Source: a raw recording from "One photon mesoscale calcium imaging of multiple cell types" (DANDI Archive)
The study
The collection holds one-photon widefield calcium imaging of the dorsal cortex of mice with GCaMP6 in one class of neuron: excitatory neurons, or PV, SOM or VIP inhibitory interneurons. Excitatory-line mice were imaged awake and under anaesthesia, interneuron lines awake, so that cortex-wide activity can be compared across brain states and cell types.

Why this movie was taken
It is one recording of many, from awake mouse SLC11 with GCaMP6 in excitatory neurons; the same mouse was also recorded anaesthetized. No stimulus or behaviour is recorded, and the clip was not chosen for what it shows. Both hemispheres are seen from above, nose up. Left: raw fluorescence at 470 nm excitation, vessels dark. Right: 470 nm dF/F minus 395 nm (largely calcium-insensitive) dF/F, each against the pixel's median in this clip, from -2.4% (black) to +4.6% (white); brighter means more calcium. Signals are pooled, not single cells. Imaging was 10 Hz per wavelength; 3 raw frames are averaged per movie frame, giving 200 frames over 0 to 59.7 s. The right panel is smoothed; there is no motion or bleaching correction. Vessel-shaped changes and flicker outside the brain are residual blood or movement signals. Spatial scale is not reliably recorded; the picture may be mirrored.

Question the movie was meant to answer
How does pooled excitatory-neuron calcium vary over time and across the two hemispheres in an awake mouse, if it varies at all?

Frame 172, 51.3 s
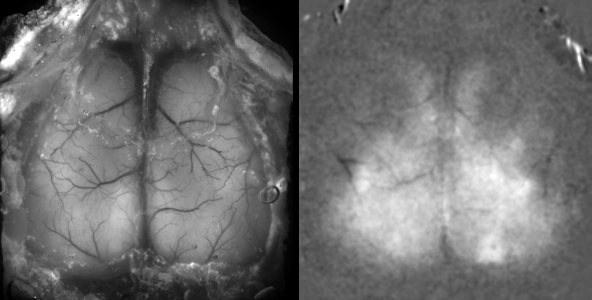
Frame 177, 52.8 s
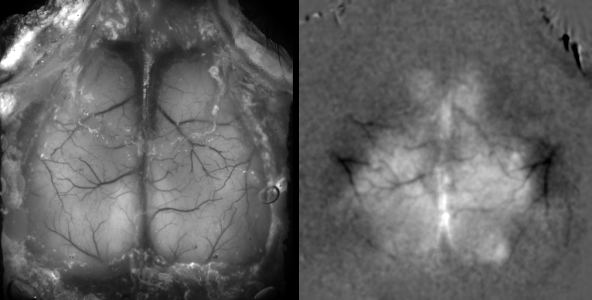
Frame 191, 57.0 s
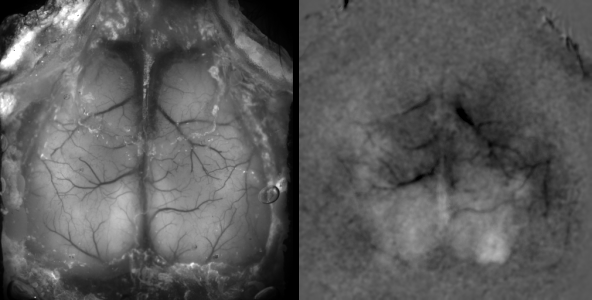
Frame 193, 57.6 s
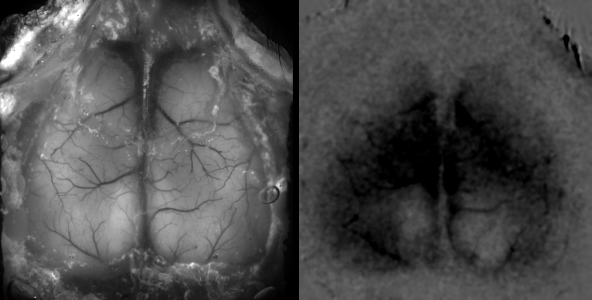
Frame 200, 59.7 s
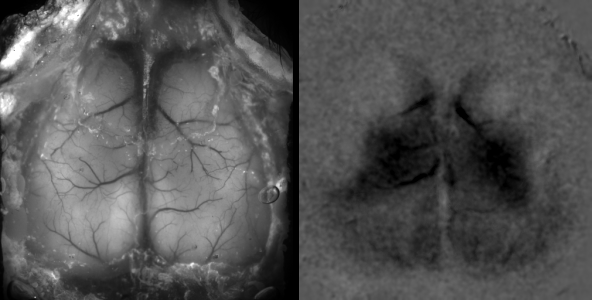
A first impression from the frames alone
After about 14 s of surges, the strongest sites collapse into a deep shared trough and stay low while visual cortex recovers. The frames show a bilateral loss reaching the display floor by 57.6-57.9 s, sparing rounded visual islands, with the somatosensory-parietal pair still low at 59.7 s. In my notes the uncorrected fluorescence there falls by about 10%, more than the reference. Haemoglobin absorbs more near 395 nm than at 470 nm, so blood alone should usually pull the reference down more, which favours lost calcium. Inference: adaptation, recruited inhibition or abrupt loss of arousal drive silences the areas that worked hardest. Blood still contributes, because veins are strikingly dark, and the clip-median baseline is raised by the surges.

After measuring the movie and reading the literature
Post-surge dark trough may be mostly blood signal
When one 14-second burst of cortical activity ended in an awake mouse, the calcium signal really fell, but whether it fell below resting level cannot be told, because blood absorption left behind by the simple subtraction could account for most of that part.

First, what could not be done. The test this claim needs is a fitted two-wavelength blood model, with GFP controls and the seconds after the clip; none is available here. What follows rests on one event in one mouse.

The trough is in the pixels. After about 14 s of strong bilateral activity, somatosensory-parietal and medial frontal cortex darken from frame 191, reach the display floor around 193-195 and remain low at frame 200, while visual cortex returns close to rest. It survives a pre-surge baseline, and in-plane brain shift is negligible.

Two parts of the description fail. Raw fluorescence falls to about -8%, not 10%, and two thirds of that deficit is shared by the reconstructed 395 nm reference. The strongest sites do not collapse selectively: visual cortex surged as hard and recovered, and the top fifth of 281 blocks end scarcely lower than the rest.

Some calcium was lost: from frame 190 to 194 the parietal 470 nm signal drops 3.7 points and the reference 0.9. The surge ended. Whether neurons fell below rest depends on how much blood dims 470 nm relative to 395 nm. The movie assumes a ratio of 1. Lateral cortex suggests 1.3 to 1.6. At 1.3 the deep trough shrinks from -2.2 to about -0.5, near quiet variation; at 1.5 it is gone. So subtraction alone could have produced most of the trough.

Several measurements go against that reading. Vessel texture gives a ratio near 1 in one direction of regression, and an earlier parietal dip also needs only about 1. SLC13's surge ends with an equally deep reference dip, yet no trough at unit gain; a higher gain fits only if much of its calcium was still present. Lateral slopes exceed 1 on both sides in 4 of 6 movies, not all, and may include calcium. Parietal cortex also dips again in the last frames while the reference is nearly flat.

The trough does not repeat. By one fixed rule, 3 other movies contain a surge ending and 0 of 3 reach below -0.51 in the next 10 frames, against about -2.1 here. This weakens a general post-surge silencing, and equally a general blood artefact at every surge ending.

I put incomplete blood correction at about 50%, real quieting as a substantial contributor at about 35%. Adaptation, inhibition and loss of arousal are untested. Below-rest calcium on stopping is already reported for motorised walking, and blood-driven fluorescence changes are documented in GFP mice. A paper using an SLC line and the same wavelengths regresses out the reference, a step missing here. The likely source paper could not be read.

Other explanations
1. Real sub-baseline quieting of excitatory cells (adaptation, recruited inhibition or loss of arousal drive), about 35% as a substantial contributor. For: no trough in SLC13 despite an equally deep reference dip; late SS residue at gain 1.3, and renewed deepening at f198-200 with the reference nearly flat; one motorised-treadmill study reports calcium below rest on stopping. Against: gone at gain 1.5; 0 of 3 other surge endings; does not select the hardest-working sites. Which of the three mechanisms is untested: no spikes, behaviour or inhibitory cells were recorded in this mouse.
2. Blood oxygenation changes that affect 470 and 395 nm differently, about 10% on its own. For: the lag between minima and the dark veins. Cannot be separated from a gain error with two wavelengths.
3. Calcium sensitivity of 395 nm excitation (below the GCaMP isosbestic point, established knowledge) exaggerating calcium changes: possible, not testable here.
4. Raised clip-median baseline: rejected; it changes SS at f194 by about 0.1 and late by up to about 0.5 points.
5. In-plane brain shift: rejected as the main cause; axial movement untested.
6. Bleaching: implausible; the drop takes about 1 s and partly reverses.

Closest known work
Nearest: PMC10120783 (passages opened), wide-field GCaMP6f in walking mice. Same: cortex-wide calcium falls below rest when motorised walking stops, with large decreases in the 3 s after. Differs: many events, measured behaviour, largest decreases in peripheral nodes while stopping; spontaneous stopping shows no such drop. Left as new, if real: a somatosensory-parietal focus with visual cortex recovering, seen in one event.
PMC12119086 (opened): activity-independent GFP changes with locomotion and visual stimuli, attributed to haemodynamic occlusion. Same: the artefact class. Differs: no surge endings.
PMC5883328 (passages opened): arousal hyperpolarises S1 barrel cortex; haemodynamic signals correlate negatively with running everywhere. Differs: voltage, during running.
PMC11785022 (passages opened): post-stimulus blood-volume undershoot. Differs: blood volume falls there, whereas the reference here indicates more absorption.
PMC9687960 (passages opened): review; the 405 nm signal is scaled before subtraction.
PMC10764905 (passages opened): SLC mice at 470/395 nm with the reference regressed out. Differs: resting networks.

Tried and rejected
Clip-median baseline as cause: rejected. In-plane motion as main cause: rejected; the skin/skull registration returned exactly zero everywhere and was not relied on. Surge size as predictor of the trough: weak. Vessel-texture gain: the two regression directions disagree (0.9-1.1 vs 1.1-1.25 in SS), so it settles nothing. Other surge endings: searched with a fixed rule (5-frame SS mean above 0.8 for at least 20 frames); it dates this clip's own ending to f179, earlier than the collapse at f191, so its boundaries are rough. Projection and excerpting: unit-gain subtraction can produce a trough; the display floor hides true depth at f193-195; 3-frame averaging and smoothing cannot create a 3 s bilateral drop but blur its timing; the clip ends at f200, so recovery is unseen. The reference had to be rebuilt from 8-bit panels with unknown damping, so all gains are approximate.

